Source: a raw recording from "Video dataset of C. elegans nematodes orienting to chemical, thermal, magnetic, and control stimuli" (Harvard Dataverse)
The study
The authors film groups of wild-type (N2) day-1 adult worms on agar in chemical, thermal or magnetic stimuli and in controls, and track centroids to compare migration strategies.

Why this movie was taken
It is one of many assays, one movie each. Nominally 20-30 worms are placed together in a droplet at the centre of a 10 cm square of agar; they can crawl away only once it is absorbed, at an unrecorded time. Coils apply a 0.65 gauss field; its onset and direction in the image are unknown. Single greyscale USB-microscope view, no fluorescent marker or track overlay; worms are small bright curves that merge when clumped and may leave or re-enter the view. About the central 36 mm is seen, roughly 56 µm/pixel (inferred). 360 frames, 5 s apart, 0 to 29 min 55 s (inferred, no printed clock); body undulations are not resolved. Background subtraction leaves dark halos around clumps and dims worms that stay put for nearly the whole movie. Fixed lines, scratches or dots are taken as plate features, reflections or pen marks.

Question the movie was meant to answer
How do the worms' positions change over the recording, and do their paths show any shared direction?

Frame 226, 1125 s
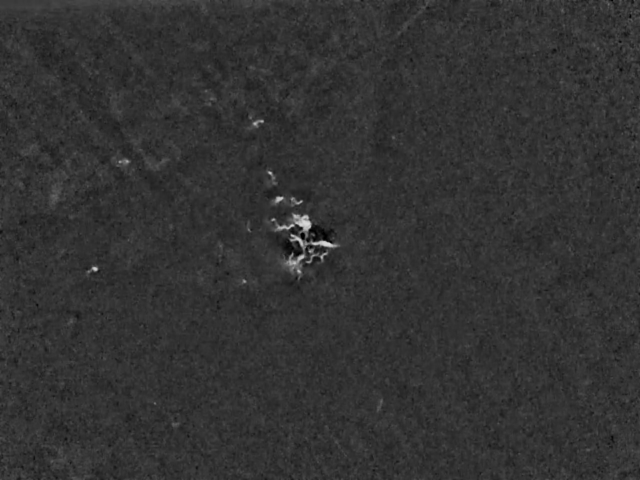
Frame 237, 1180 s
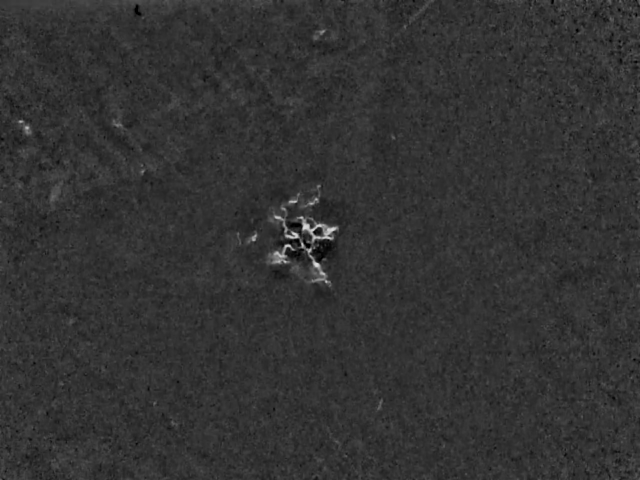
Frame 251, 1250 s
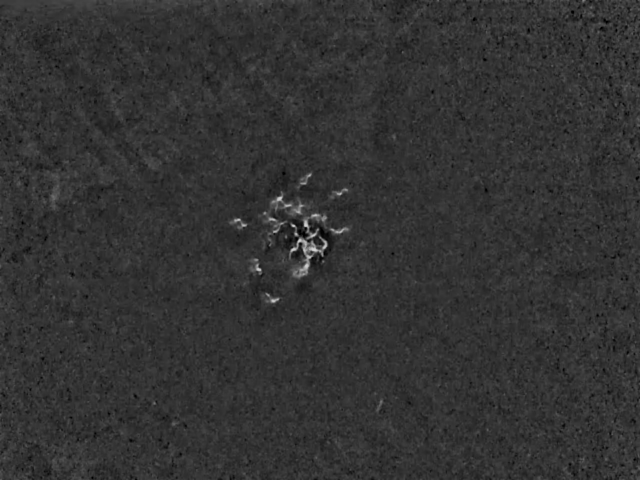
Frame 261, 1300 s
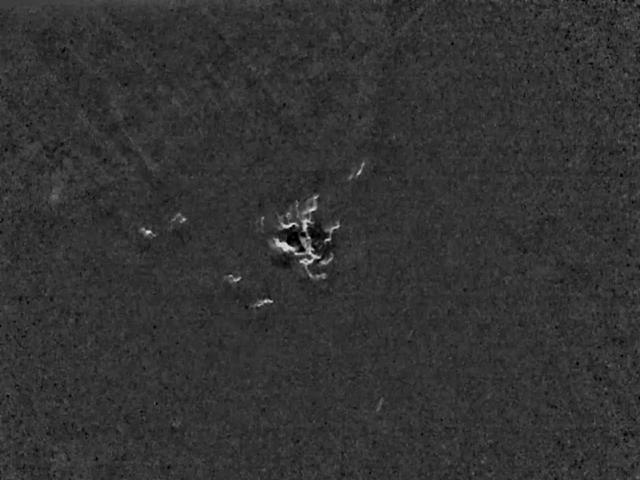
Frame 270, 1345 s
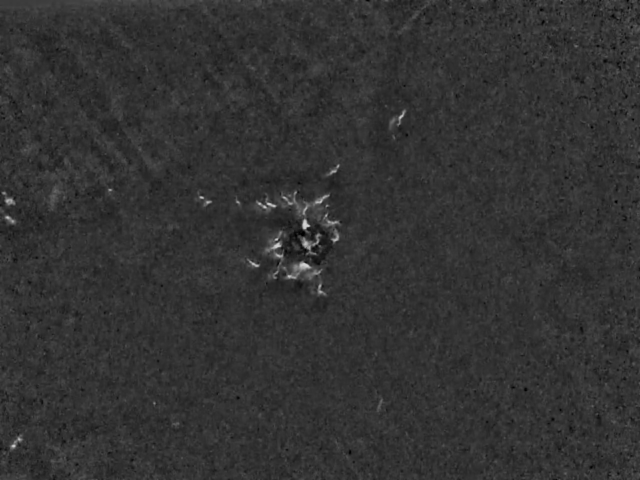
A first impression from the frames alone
Early long-distance exits share one broad sector, and the sharing fades later. Seen: nearly all worms beyond about 8 mm before 1400 s lie in one half of the plate, although failed exits had probed several sides and the network has arms all round. Earlier measurements gave a mean vector length of 0.80 (11 crossings) up to 1400 s and 0.46 (11 crossings) afterwards. A second field movie favoured the same side, and two controls showed little or no clustering. Inference: a weak magnetic bias would fit. So would uneven drying, worms following one another, a heat or light gradient, or agar texture, since the favoured sector overlaps the streaked part of the plate. The fading could mean that the cue or wet patch disappeared, that the worms' state changed, or that turning worms crossed late.

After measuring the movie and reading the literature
Worms leave one side, matching plate texture
In one magnetic-field test, all 12 worm exits counted more than about 8 mm from the clump in the first 23 minutes fell in one half of the plate, but that half is also where the image was already streaked and rough, so the field need not be the cause.

What cannot be tested comes first: the field's direction is unknown, and no control was filmed on this movie's setup. Nothing here can show that worms sensed the field.

What is seen is one-sided departure. The worms begin as one clump and crawl out from about 16 minutes. Before 1400 s, 12 of 12 outward crossings of the 8 mm circle fall in one half of the plate, with vector length about 0.77. Detection is equally good in every direction, and changing the centre or threshold leaves the result standing. The weak point is independence. Merging exits within 20 s leaves six early events and still gives p = 0.006, but merging within 40 s leaves three and p = 0.085. Some of the agreement may therefore be worms leaving together, although successive leavers are no more alike than shuffled ones.

The claimed fading is weak. After 1400 s vector length is 0.59, and 13 of 15 crossings remain in the same half. The change at that time is not significant (p = 0.16); a search-corrected test gives 0.018 to 0.14 depending on radius.

LINMTX_7 repeats the pattern (18 of 19 in the same half). Two other field movies are too sparse. Over whole movies neither control clusters. Two findings spoil that contrast. First, the two clustered movies share a streaked background that the other four lack, and in both the rough side lies within 10 to 13 degrees of where worms spend their time. Across the four late-starting movies, counting the pair as one, texture and occupancy match better than rotated versions (p = 0.008), though the sham alone does not match and the test was chosen after seeing the maps. Second, the sham-current movie, with no net field, sends 4 of its 5 early exits to the same image half and spreads later; its early worm-frames are as one-sided as the field movie's. Five exits prove little, but they do not support a magnetic contrast. In its favour, all four field movies have longer occupancy vectors than both controls, which cannot reach p = 0.05.

The nearest opened paper, PMC5898909, found no plate-level orientation and warned that worms on one plate are not independent; PMC9985618 agrees. PMC4525075 and PMC5898907 argue for a hunger-dependent heading. The source preprint could not be read.

My judgement: a real one-sided early exit in this movie, most likely from a plate or rig asymmetry, next from shared departure. The cause is untested. The deciding experiment is turning the field while plate, lamp and camera stay still, with a sham run on the same setup.

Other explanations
1. Worms influencing one another or leaving in a few bursts: about 30%. For: early exits reduce to 3 bouts at 40 s merging, p 0.085; PMC5898909 and PMC9985618 warn of non-independence. Against: successive bearings no closer than shuffled (p 0.36; LINMTX_7 at 9.5 mm does reach p 0.042, 1 of 18 movie-radius tests, not corrected); 6 bouts at 20 s merging give p 0.006.

2. Weak magnetic orientation: about 10%. For: occupancy vectors 0.60, 0.57, 0.50, 0.82 in 4 of 4 field movies against 0.14 and 0.28 in 2 of 2 controls. Against: 4 versus 2 can reach only p = 1/15; two of the four rest on few worms; the sham's early worm-frames (R 0.84, same side) do not differ from the field movie; field direction unknown; setup confounded; blinded replications negative.

3. Chance, picked after viewing: about 8%.

4. Detection or projection artefact: about 2%. Synthetic recovery is even.

Fading: post hoc cut and a few loopers (most likely); real broadening by hunger or an equalising plate (possible). A hunger reversal predicts about 180 deg; the mean moved about 40 deg and 13 of 15 late crossings stay in the same half.

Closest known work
NEAREST: PMC5898909 (Landler 2018, opened). Same: worms on plates in coils; single-plate headings can look directed but the plate is the proper unit; worms on one plate are not independent. Differs: endpoint scoring, no time course.
- PMC9985618 (2023, opened). Same: plate means random in zero and Earth-strength fields; worms can influence each other. Differs: endpoint, blinded, 30 or more worms per plate.
- PMC4525075 (2015, opened). Same: N2 adults share a heading in an Earth-strength field, reversed by 30 min starvation. Differs: pooled headings relative to a known field.
- PMC5898907 (reply, opened). Same: proposes direction switching inside long assays. Differs: no per-movie tracks.
- PMC11953739 (abstract only; not opened). Same: opposed arenas and a dispersal measure guard against unknown gradients. Differs: odours.

Left as new: only the within-movie timing and the co-location with background texture in this dataset.

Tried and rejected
- Directional detection bias: rejected.
- Wrong source centre or threshold: no material change.
- Split worms: blobs merged and crossings deduplicated, R changed little. Re-entering worms may still be counted twice.
- Following the previous leaver: no evidence in the main movie.
- "Controls show little clustering" as a clean contrast: rejected for the early period, where the sham is one-sided in few worms.
- Fixed 1400 s fading: not significant; later cuts look stronger but are post hoc.
- Unshifted background comparison missed the shared streaks (0.01); allowing a shift found them (0.65).
- Could raw-data handling create it? The view is one plane with no projection or averaging; background subtraction dims still worms but recovered moving synthetic worms equally in all directions. The texture map is a temporal median and may contain still worms or lighting. Worms leaving the 36 mm view are lost.
- Not testable: control on the streaked setup, rotated field, field onset.

